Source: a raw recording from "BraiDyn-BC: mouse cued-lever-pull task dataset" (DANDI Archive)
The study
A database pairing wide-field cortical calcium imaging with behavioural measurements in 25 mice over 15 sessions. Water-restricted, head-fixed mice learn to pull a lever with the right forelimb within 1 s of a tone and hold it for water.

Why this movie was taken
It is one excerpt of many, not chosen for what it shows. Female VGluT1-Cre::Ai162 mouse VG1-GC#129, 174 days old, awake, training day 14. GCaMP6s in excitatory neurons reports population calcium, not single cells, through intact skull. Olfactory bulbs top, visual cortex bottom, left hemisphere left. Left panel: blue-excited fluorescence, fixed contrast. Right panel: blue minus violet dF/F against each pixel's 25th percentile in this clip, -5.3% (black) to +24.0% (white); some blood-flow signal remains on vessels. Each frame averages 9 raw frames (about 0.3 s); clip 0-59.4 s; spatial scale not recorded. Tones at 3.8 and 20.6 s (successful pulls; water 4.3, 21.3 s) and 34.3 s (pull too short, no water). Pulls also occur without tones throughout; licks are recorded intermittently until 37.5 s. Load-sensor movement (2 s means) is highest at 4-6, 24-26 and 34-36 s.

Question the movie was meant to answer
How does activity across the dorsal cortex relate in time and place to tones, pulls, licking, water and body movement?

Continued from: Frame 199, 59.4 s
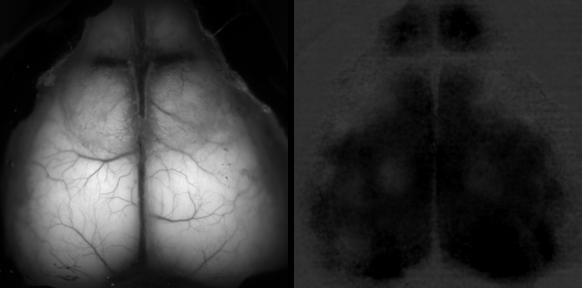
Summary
Excitatory cortical populations work as paired regional networks: sensory input, motor drive and arousal raise spiking and calcium, while callosal links and shared drive keep the hemispheres similar (left-right correlation 0.82 in visual cortex, above 0.9 elsewhere). Activity was already present in paired somatosensory areas at 0 s. Broad activation accompanied the trials near 4.5, 21.3 and 34.5 s, but similar rises came with uncued pulls, as at 9.9-10.2 and 28.8 s. Averaged over 19 pull bouts, limb and forelimb cortex was low just before the pull and peaked 0.3-0.6 s after it, retrosplenial and medial frontal cortex peaked at pull onset, and the olfactory bulbs were lowest at onset and peaked about 0.9 s later. Visual cortex dominated at 12.6-12.9, 26.4 and 31.5 s, often as somatosensory cortex fell. After the failed pull, activity lasted about 4 s and collapsed by 39.0 s. Later, without licks, cortex alternated between lows and brief pulses around uncued pulls, and the bulbs were mostly low, ending in a near-global low. The midline sinus flashed with most pulls, so blood flow or brain motion inflates broad rises.

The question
The movie answers this partly. Cortical activity follows movement best: in 2 s bins, forelimb somatosensory calcium tracked load-sensor movement (rank correlation about 0.8), whereas retrosplenial cortex did not (about 0). Around pulls, midline cortex leads or coincides with onset and somatosensory cortex follows. No distinct tone response can be isolated. Cortex did not rise in the first frame after the tones at 3.8 and 20.6 s, but did with the pull or licks that followed; the small step at 34.2 s straddles the tone, and auditory cortex is barely in view. Licking coincided with the lateral face-territory surge at 22.9-23.4 s, but not with any such activity at 26.9-28.2 s. Water is not required for strong activation, since it also followed the unrewarded pull (35.1-38.1 s). The expected left forelimb excess appeared at 23.4 and 54.3-54.6 s, but the right led at 4.5, 9.9 and 34.8 s. Movement at 24-26 s accompanied a regional pattern, so movement does not always recruit all cortex. Tone, pull, licking and water overlap, so many trials should be averaged in a model with all events.

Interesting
1. Retrosplenial and medial frontal cortex rose before somatosensory cortex around many uncued pulls (16.9, 28.8, 43.6, 47.3, 53.4, 57.5 s). This may be a transition from rest to self-initiated action. In another lever-pull study, cortex changed seconds before such pulls (PMC9671502). The lead was weak or absent in two other sessions of this mouse, and several pulls here lacked it. Confidence is moderate in the sequence in this clip, low that it is general or causal. Test it by aligning to uncued pulls across sessions with pupil and body video, then silence retrosplenial cortex.

2. The olfactory bulbs rose 0.6-1.2 s after most pulls, with or without water. They also rose after pulls in this mouse's resting session, where no water was given. Sniffing may therefore be coupled to pulling rather than to reward; bulb output follows the sniff rhythm in other mice (PMC7378796). The late fall is unlikely to be uniform bleaching, because retrosplenial cortex hardly fell and the bulbs could swing back within a second. Confidence is moderate in the timing, low in the cause. Record respiration and compare rewarded, omitted and uncued pulls.

3. Regional opposition sits on top of shared activity. Visual and forelimb somatosensory signals were positively correlated overall (about 0.5) and opposed each other only at times (16.2, 26.4, 48.3 s). With the shared signal removed, the sharpest opposition was between retrosplenial and limb or forelimb cortex (about -0.7), though removing it can itself create negative correlations. Confidence is moderate in the pattern, low in the mechanism. Correlate regions by pupil and movement state, including in darkness, with independent haemodynamic correction.

